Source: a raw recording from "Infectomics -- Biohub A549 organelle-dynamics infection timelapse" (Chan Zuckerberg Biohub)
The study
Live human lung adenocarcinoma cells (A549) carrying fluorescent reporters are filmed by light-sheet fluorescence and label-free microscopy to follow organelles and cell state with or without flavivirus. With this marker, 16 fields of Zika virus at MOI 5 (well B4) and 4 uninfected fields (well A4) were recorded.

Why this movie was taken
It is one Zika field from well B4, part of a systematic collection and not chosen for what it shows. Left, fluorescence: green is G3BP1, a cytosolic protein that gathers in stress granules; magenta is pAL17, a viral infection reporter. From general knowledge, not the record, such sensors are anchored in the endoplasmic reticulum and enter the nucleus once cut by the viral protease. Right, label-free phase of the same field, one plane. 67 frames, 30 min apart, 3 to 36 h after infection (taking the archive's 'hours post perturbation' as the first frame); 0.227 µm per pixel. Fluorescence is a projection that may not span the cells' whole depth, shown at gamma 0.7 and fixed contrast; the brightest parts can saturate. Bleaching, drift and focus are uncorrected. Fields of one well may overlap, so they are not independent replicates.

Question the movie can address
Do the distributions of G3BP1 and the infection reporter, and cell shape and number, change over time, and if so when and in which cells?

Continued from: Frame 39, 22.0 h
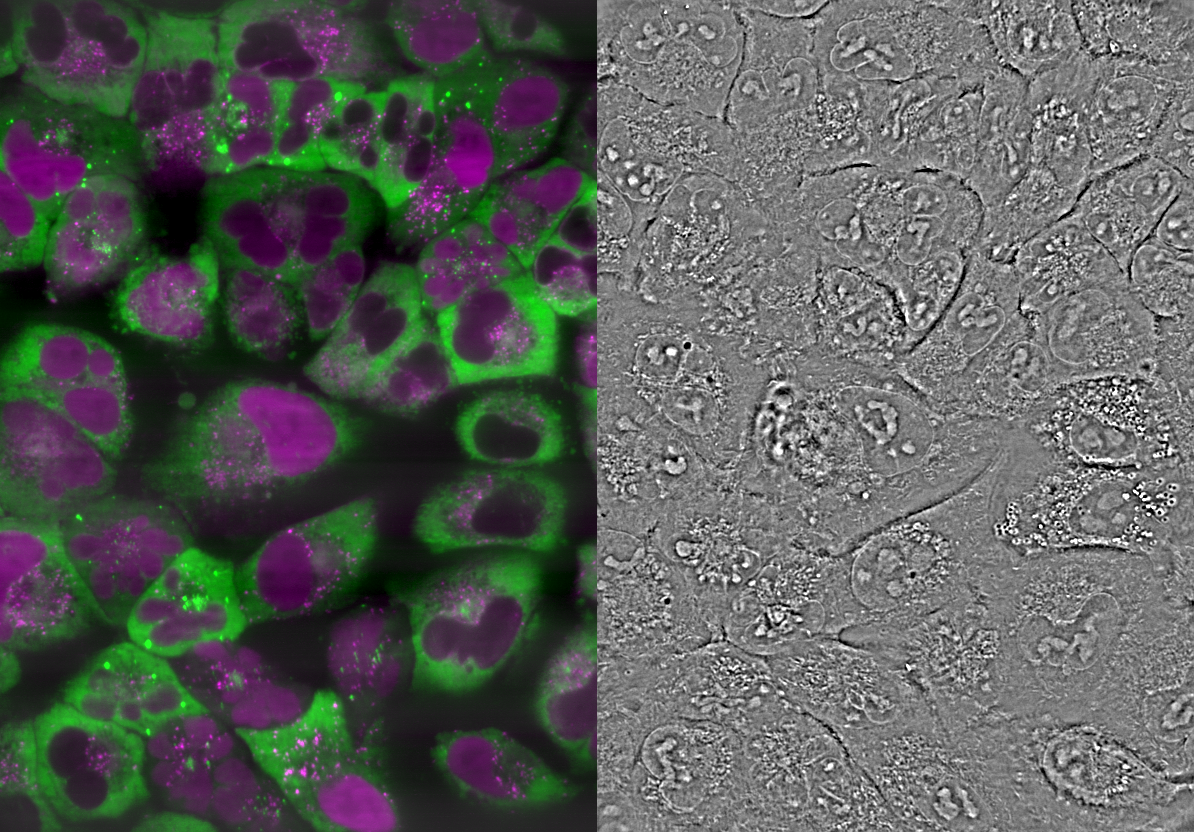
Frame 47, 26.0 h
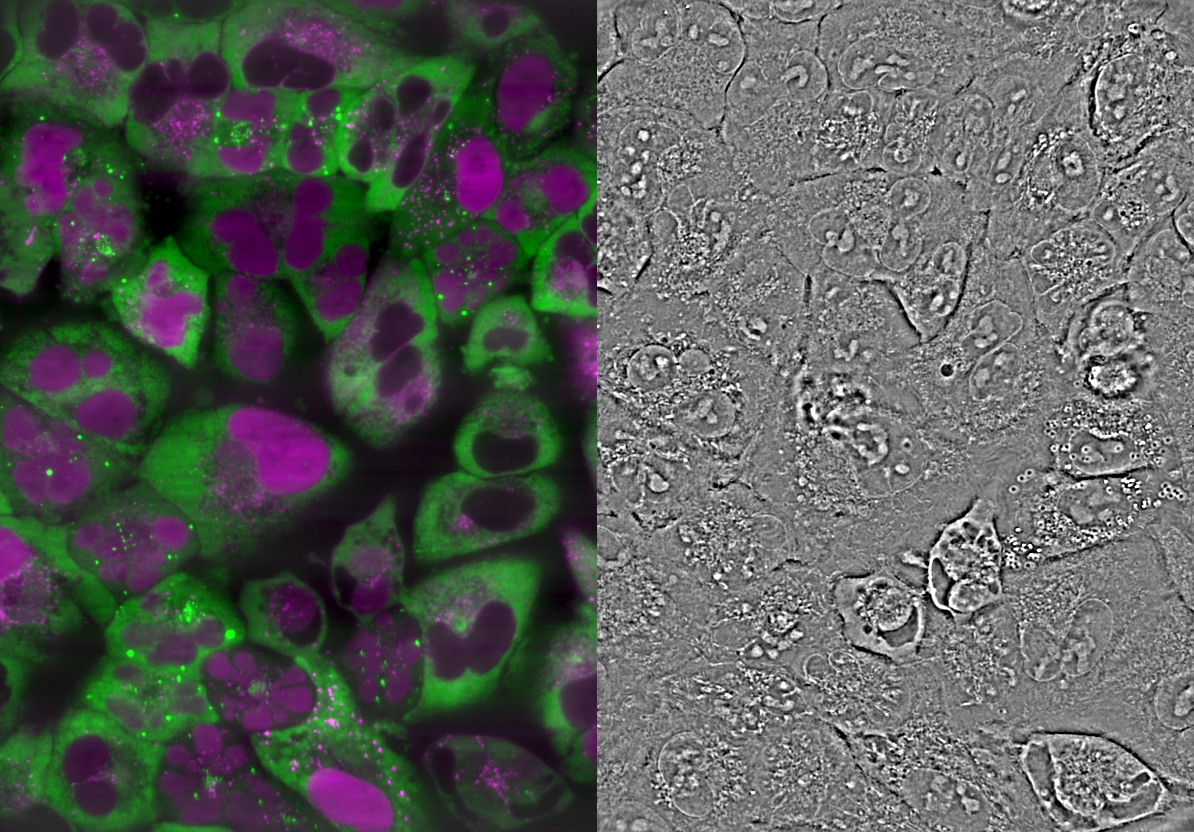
The culture keeps dividing at 26 h while G3BP1 condensation reaches cells with less G3BP1. Low- and moderate-expressing cells at the left edge and on the upper right gain or hold discrete foci, and the bright left-hand candidate keeps its own. Cells as bright in uninfected fields lack them, so high expression alone is a weak explanation. Translation arrest is plausible, but nothing here identifies the foci as stress granules.

Below the large bright-nucleus central cell, its neighbour opens its envelope by 24.0 h, rounds by 24.5 h and becomes two daughters by 25.5 h, whose nuclei regain reporter at 26.0 h. Clear, G3BP1-free cavities are already visible in it as it enters mitosis, and one lies beside each daughter's nucleus at 26.0 h. The lower-right cell has a bright reporter-filled nucleus and G3BP1 foci at 25.0 h; by 26.0 h the reporter has lost its nuclear boundary, large cavities ring the cell and it is contracting, probably entering mitosis. The bright cell above the vesicle-packed pair rounds with diffuse G3BP1, then cleaves by 26.0 h.

The small multipolar-division daughter smooths its margin and loses its peripheral droplets, supporting blebs. Upper-right and central nuclei go on gaining reporter, whereas the vesicle-packed pair's stay reporter-poor.

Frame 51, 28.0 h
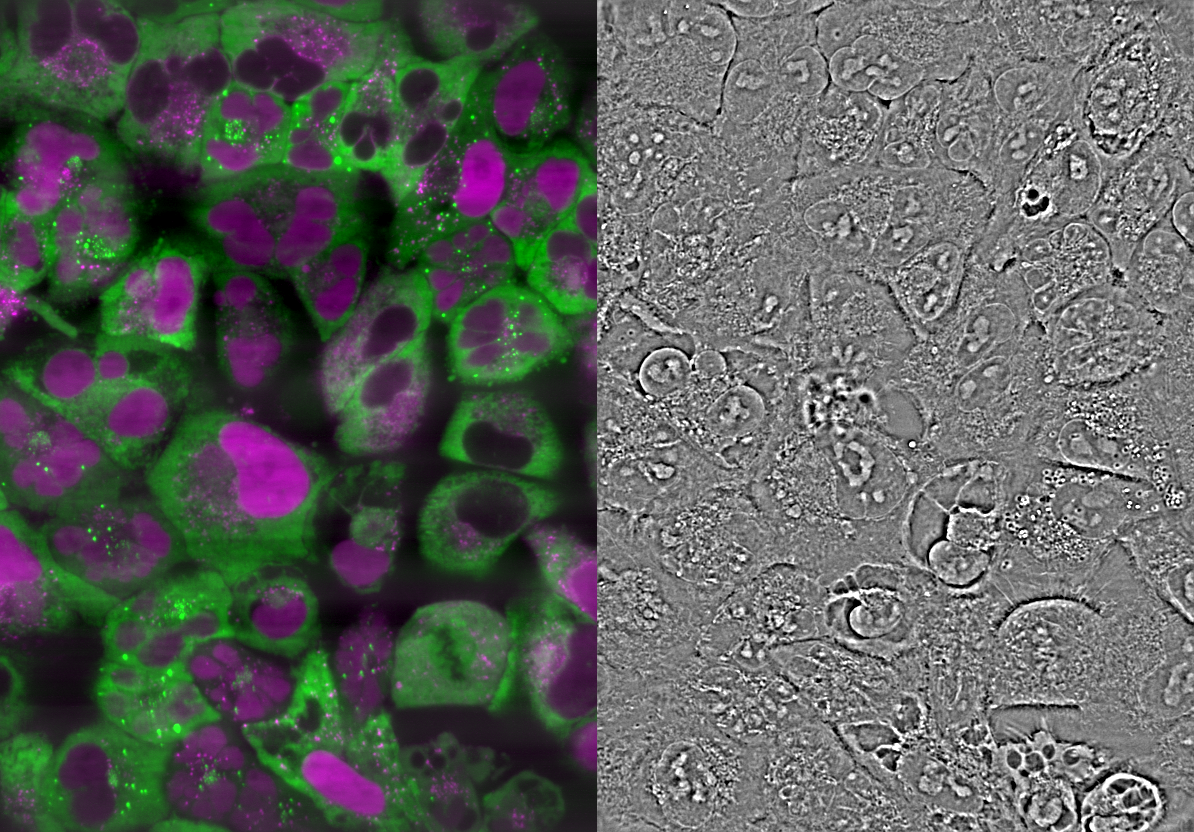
Several cells are now swelling with large cytoplasmic vacuoles. The cavities first seen around mitosis in the two sisters born by 25.5 h enlarge beside their reporter-containing nuclei and displace G3BP1, most strongly in the right sister. The bottom bright-nucleus cell gains round G3BP1-free cavities by 27.0–28.0 h, and smaller phase-clear crescents appear at 28.0 h beside the nuclei of a left-hand cell with several reporter-filled nuclei. In other work Zika drives ER-derived vacuolation and paraptosis-like death [PMC6971992]. Similar cavities occur in another Zika field but not in the uninfected fields examined, so a link to infection is plausible; endosomal swelling could look alike.

The lower-right cell rounds at 26.5 h with large cavities, blebs by 27.5 h and becomes two dim, vacuolated bodies at 28.0 h. Abnormal division or death both fit.

The daughters above the vesicle-packed pair come back together by 27.5 h within one outline holding several nuclear lobes, so cytokinesis probably failed, though overlap is possible. G3BP1 foci appear there after mitosis, as in earlier bright daughters.

Mitosis still starts: the large lower-right cell with a notched nucleus opens its envelope by 27.5 h and has probably aligned its chromosomes at 28.0 h.

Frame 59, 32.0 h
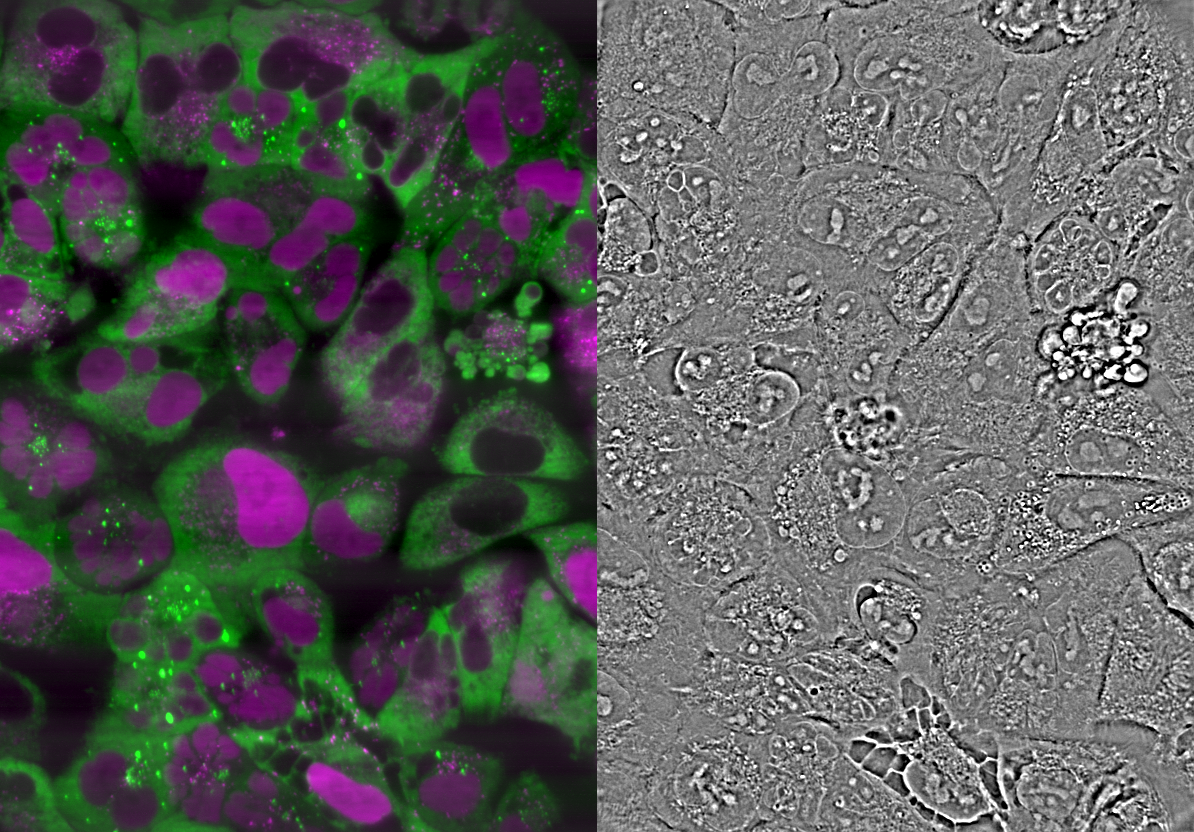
Much of the vacuolation recedes, so swelling by itself does not commit these cells to die. The right sister's cavities shrink, and by 32.0 h it has a flat, G3BP1-filled cytoplasm again. The left sister swells most at 30.0–31.0 h and shrinks its cavity by 32.0 h, staying compact. The left-hand cell with several reporter-filled nuclei swells at 29.0–31.0 h without dividing, then partly recovers, so this is not just a post-mitotic effect. The two dim lower-right bodies also become flattened, nucleated cells, one with G3BP1 foci, favouring a completed division over death. Osmotic, endosomal or ER swelling would fit. The bottom bright-nucleus cell keeps extensive cavities.

The probable failed-cytokinesis cell above the vesicle-packed pair dies abruptly. Its G3BP1 foci persist around lobed nuclei through 31.5 h, but by 32.0 h it is a cluster of blebs, consistent with apoptosis. Genome imbalance, prolonged stress or infection could contribute, and its nuclei showed no strong reporter rise beforehand.

The aligned lower-right cell divides by 28.5 h, and its left daughter's nucleus becomes lobed; its right-hand neighbour opens its envelope by 32.0 h. Several upper nuclei grow richer in reporter, and about half the field's nuclei now outshine their cytoplasm, as none do in uninfected fields.

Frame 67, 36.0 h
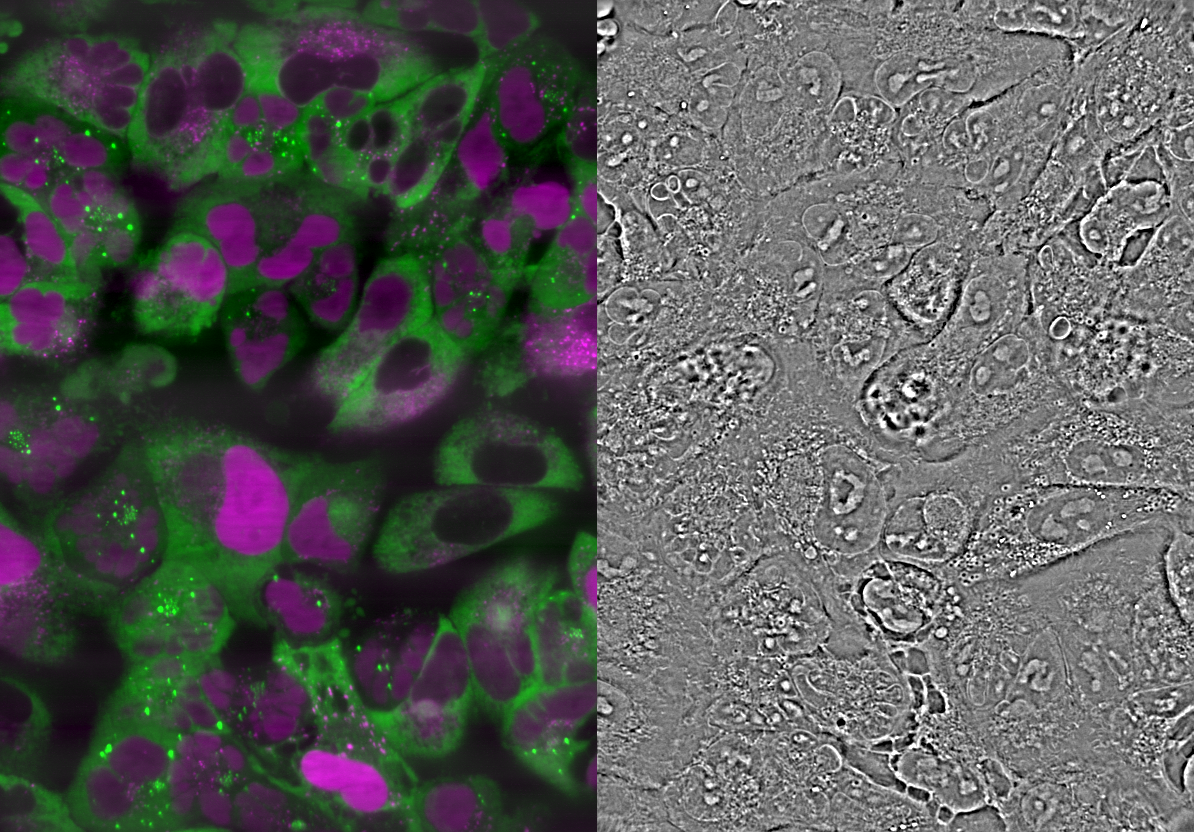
Division and death continue side by side to the end. The right-edge cell that had opened its envelope cleaves by 33.0 h into two rounded, blebbing daughters with re-formed nuclei by 33.5 h, and by 34.5 h one of them has bright G3BP1 foci.

The left-hand cell with several reporter-filled nuclei dies differently from the apoptotic cell. After partly recovering from earlier vacuolation it is still spread at 33.0 h; by 33.5 h it is rounded and ringed by cavities, and by 34.0 h its G3BP1 is reduced to a core and strands between cavities and nuclear reporter has faded. A dim body remains at 36.0 h. Loss of membrane integrity is likely; paraptosis-like Zika killing is possible, but so is secondary necrosis. The earlier apoptotic fragments lose G3BP1 and break down. The left sister's recovery does not hold: it rounds with thin, dim cytoplasm around a reporter-containing nucleus, perhaps dying.

The first dead cell's remains shift away from its living sister toward the cell above, weakening my engulfment reading. That sister's nucleus now holds about three times its 8–14 h reporter level, reached by gradual import without division. Uninfected fields show no such rise, so viral protease is the probable cause, though no viral stain confirms it. The vesicle-packed pair survives with reporter-poor nuclei.

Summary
These A549 cells first behave as an ordinary growing epithelium. From 3 to 14 h they migrate into gaps, polarise and divide, with diffuse G3BP1 excluded from nuclei and the infection reporter mainly in juxtanuclear puncta. Divisions continue to 33.5 h, but some fail: a multipolar mitosis around 17 h partly fuses back by 18 h, and a pair born by 26 h rejoins by 27.5 h. During mitosis, nuclear reporter disperses and returns in daughters, as a soluble, re-imported pool would.

Nuclear reporter is flat until about 14 h, then rises gradually in interphase cells. In the best-followed one, the right-hand of two sisters born in the central gap, it starts at about 14.5 h, nearly doubles by 18.5 h and triples by 36 h. Protease-cleaved reporter is the probable explanation. G3BP1 foci appear at about 18 h, multiply to about 30 h and persist to 36 h, possibly as stress granules after translation arrest. Deaths are few: apoptosis-like collapse at 16.5 and 32 h, and vacuolation followed by probable lysis at 33.5–34 h. Vacuoles elsewhere often shrink again.

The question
Yes: both distributions change. Nuclei brighter than their surrounding cytoplasm are almost absent through 12 h, about a quarter of those measured at 18 h, two fifths at 21 h and half to three fifths at 30–33 h. In two uninfected fields they stay at or below about 6% throughout. Sharp G3BP1 spots increase about fivefold between 3–15 h and 30 h; the uninfected fields show no sustained increase. A second Zika field, from the same well, shows both changes, more weakly for G3BP1. The large central cell and the bottom cell are brightest, while the vesicle-packed pair and several upper cells stay low. Cells round mainly for mitosis or death, and large cavities appear in the Zika fields but not in the uninfected fields examined. Lobed nuclei and an occasional blebbing death also occur without virus. Divisions visibly outnumber deaths, so net growth is likely, though I did not count cells. The changes therefore track infection, but with one well per condition and no viral stain, which cells carry virus is inferred.

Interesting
1. Reporter entry and G3BP1 foci go together, yet not in proportion. At 22–36 h cells with reporter-rich nuclei carry about two to four times as many nearby foci as the rest, but the brightest central cell has few. If the reporter marks infection, granules may form early and be restrained later; in other work only about 10% of Zika-infected Huh7 cells had granules at 24 h [PMC6613768]. Confidence is moderate for the association, low for the cause. Track both signals per cell, then stain for viral antigen, dsRNA and eIF3, and try cycloheximide.

2. G3BP1 foci often follow division, as in the lower-left sister at 18 h, the upper daughters by 21 h and a right-edge daughter at 34.5 h. Dividing cells in the uninfected fields show no obvious foci, so mitosis alone is probably not enough; faulty division or mitotic entry in infected cells might trigger stress. Confidence is low. Align infected and uninfected cells to mitosis, with and without cell-cycle arrest.

3. The vesicle-packed pair survives for 33 h without dividing, gaining nuclear reporter or forming foci, with a nuclear-to-cytoplasmic reporter ratio like that of uninfected cells. It may be arrested, and perhaps resistant or uninfected. The behaviour is clear, but two cells cannot establish the cause. Stain for lipid droplets, lysosomes, senescence markers, viral RNA and entry factors, and check reporter expression and cleavability with expressed protease.

